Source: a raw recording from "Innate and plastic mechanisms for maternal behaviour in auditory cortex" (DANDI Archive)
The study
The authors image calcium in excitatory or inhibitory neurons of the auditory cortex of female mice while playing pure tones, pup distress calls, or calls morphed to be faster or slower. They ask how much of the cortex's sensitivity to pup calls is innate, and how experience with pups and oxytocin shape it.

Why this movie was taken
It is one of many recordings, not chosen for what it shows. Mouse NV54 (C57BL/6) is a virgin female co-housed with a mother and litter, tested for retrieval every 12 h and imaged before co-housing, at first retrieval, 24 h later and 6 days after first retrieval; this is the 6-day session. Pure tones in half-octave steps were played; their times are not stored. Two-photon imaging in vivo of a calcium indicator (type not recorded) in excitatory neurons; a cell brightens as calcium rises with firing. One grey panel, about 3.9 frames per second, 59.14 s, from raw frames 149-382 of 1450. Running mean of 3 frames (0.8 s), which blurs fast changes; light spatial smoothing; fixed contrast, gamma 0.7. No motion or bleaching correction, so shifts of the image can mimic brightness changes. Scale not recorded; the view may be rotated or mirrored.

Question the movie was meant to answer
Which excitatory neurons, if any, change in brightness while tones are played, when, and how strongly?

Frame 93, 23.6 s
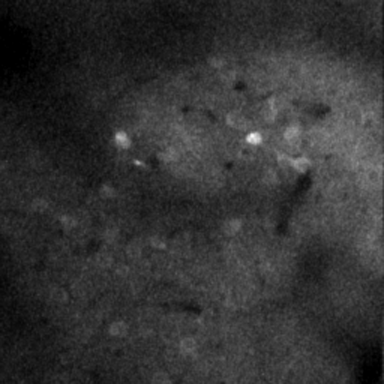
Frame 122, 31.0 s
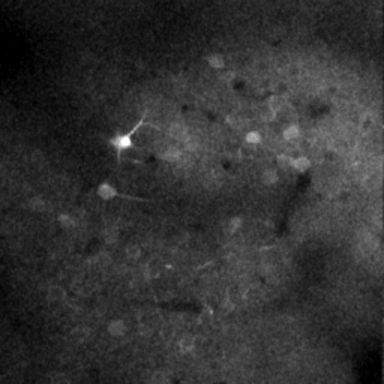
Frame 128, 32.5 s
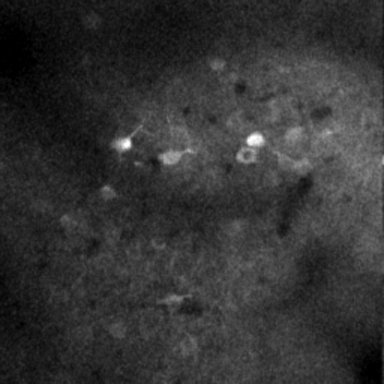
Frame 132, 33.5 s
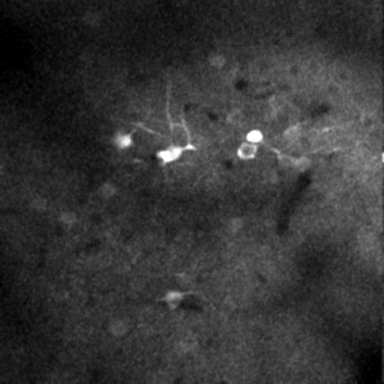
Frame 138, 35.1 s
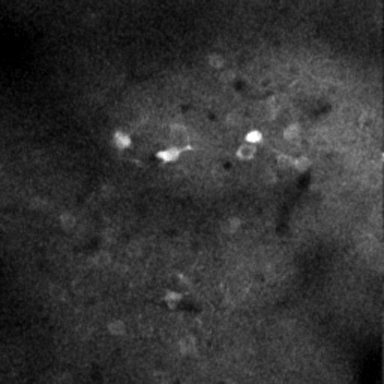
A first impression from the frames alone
A distal dendritic branch point lights up repeatedly, before or without its apparent soma. Frames: a point with a diffuse halo appears at the same place at about 20.2 s, weakly at 28.7 s and 42.5 s, then at 45.6 s and from 53.5 s on. At 55.8-56.8 s a shaft fills and joins it to the lower twin as that soma fires. That is about two seconds after the point's first brightening in this episode. The faint glow at 28.7 s also comes just before the lower twin's burst at 29.5-31.0 s, in which note 10 reports that the dendrite shows first. At 45.6 s the lower twin does not fire clearly; the upper twin rises soon after. Inference: the branch could receive strong input or generate local calcium spikes that sometimes recruit the soma. The halo suggests a process running out of the plane. Alternative: a different neuron's dendrite crosses the lower twin's shaft here.

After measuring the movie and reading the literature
Glowing branch point probably belongs to another neuron
A point that flashes near the end of a neuron's dendrite in a mouse's auditory cortex probably belongs to a second, slightly out-of-focus neuron, because in all six flashes it brightens with a cell-sized haze, and in five of the six the first neuron's dendrite stays dark.

An excitatory neuron in auditory cortex, the lower of two touching somata, sends a shaft up and right. Near its end a point with a halo flashes, sometimes before the soma fires. If it belonged to that shaft, it could be a dendrite spiking locally and recruiting its cell.

What could not be tested comes first: there is no z-stack and only 232 of 1450 frames, so nothing here traces the processes. One test favours the first reader: 3 of 6 flashes are followed within 2.6 s by a burst of the lower cell (p=0.033), though only 2 of 3 bursts are preceded (p=0.21), and two of those flashes form one episode.

The flashes are real: six, 4 to 19 times the quiet variation. Two coincide with image shifts, but the two largest do not. The running mean blurs order below about half a second; it cannot create flashes several seconds apart or a fixed halo. The excerpt limits the count of events.

The link to the soma is poor. In two of two separate bursts, calcium fills the visible shaft while point and halo do not clearly follow; a small rise (1.6 SD) in one burst cannot be excluded. In five of six flashes the shaft stays dark. Before the final episode the point correlates 0.07 with the lower soma and 0.87 with its halo, while shaft and basal process of the lower cell correlate at 0.73.

The halo suggests what the point is. It rises in six of six flashes, and in four clean events the patch is 17-22 px across, against 10-17 px in 11 other cells. Thin processes leave it to the left and downwards, not along the shaft. A slightly defocused soma with proximal dendrites would look so; a haze from some other neurite is less likely. No ring or nucleus is seen, and two other sessions of this mouse, in planes that match poorly, show no such cell.

The joining at 55.8-56.8 s falls in the broadest rise of the movie, when the upper twin, a bright neighbour and many neurites also brighten. Shared activity is therefore a sufficient, though unproven, reason for this overlap and for part of the event-order result. The two-second lead is measured from the separate flash at 53.3 s.

Silent branches are known in layer 2/3 cells (PMC8979587), so a compartmentalised branch remains possible, at about 0.1. Overlapping cells are a known source of false dendritic signals (PMC6974354; PMC5823956). The source paper could not be opened. The first reader's own alternative, a different neuron crossing the shaft, is the best reading of this one site, at about 0.85; nothing is claimed for other cells.

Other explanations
1. Compartmentalised branch of the lower twin with local events that sometimes recruit the soma (first reader). For: collinear; 3 of 6 point events precede a lower burst (p=0.033); possible weak rise of the point in one burst (+231, 1.6 SD); back-propagation can fail to raise calcium in some L2/3 branches (PMC8979587). Against: 2 of 2 strong bursts without a clear point rise; shaft dark in 5 of 6 point events; cell-sized haze with own processes; continuous test of rises not above chance (shaft p=0.63 at zero lag, 0.20 over lags 0-10; lower soma p=0.07). About 0.10.
2. Branch of the upper twin. For: zero-lag rises correlate 0.25 (p=0.011), and it rises with the point in the last two events (+1052, +4093). Against: before frame 206 r=-0.02; in 4 of 4 other upper-twin events checked (36, 68, 155, 186) the point changes +151, -12, -80, -1221. About 0.03.
3. Motion or focus artefact as the whole cause. For: shifts near 2 of 6 events. Against: the largest two without shift; similar shifts give nothing. About 0.02.
4. Another cell's neurite with scattered haze. For: sharp point. Against: compact, cell-sized patch. About 0.13, counted within 'another neuron'.

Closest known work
Nearest: PMC6974354 (passages read), L5 V1 neurons: branch-specific tuft activity is rare, compartment-specific events are mostly proximal-only, and contamination from other labelled cells may give local signals in single dendrites. Same: this pitfall. Differs: reconstructed sparse labelling, tdTomato motion channel, L5.
PMC5823956 (FISSA; passages read): two-photon ROIs are contaminated by neurites and sometimes somata above and below the plane. Same: out-of-plane cell mixed with an in-plane one. Differs: somatic ROIs.
PMC8979587 (passages read): back-propagating spikes fail to raise calcium in some L2/3 branches. Would permit a silent branch; does not predict a cell-sized haze.
PMC6664352 (listing only): review of somatic, axonal and dendritic signals.
Left as new: nothing beyond this one example.

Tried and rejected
Lag cross-correlation (broad, low). Regression map for the haze: also lit the cell at (170,155), through the shared late rise, and its 19.1 px size was not comparable with other cells; replaced by event maps at half of own maximum. The size measure fails at 215-219 (52.6 px, merged with neighbours). Circular-shift tests: continuous not significant for the lower soma or shaft, event-order significant in one direction only. Positive controls: shaft-kink 0.88, shaft-basal process 0.73. Matching to two earlier NV54 sessions: nothing at the place; blobs near (139,115) and (142,128) are displaced and were not matched. Full 1450 raw frames not available.

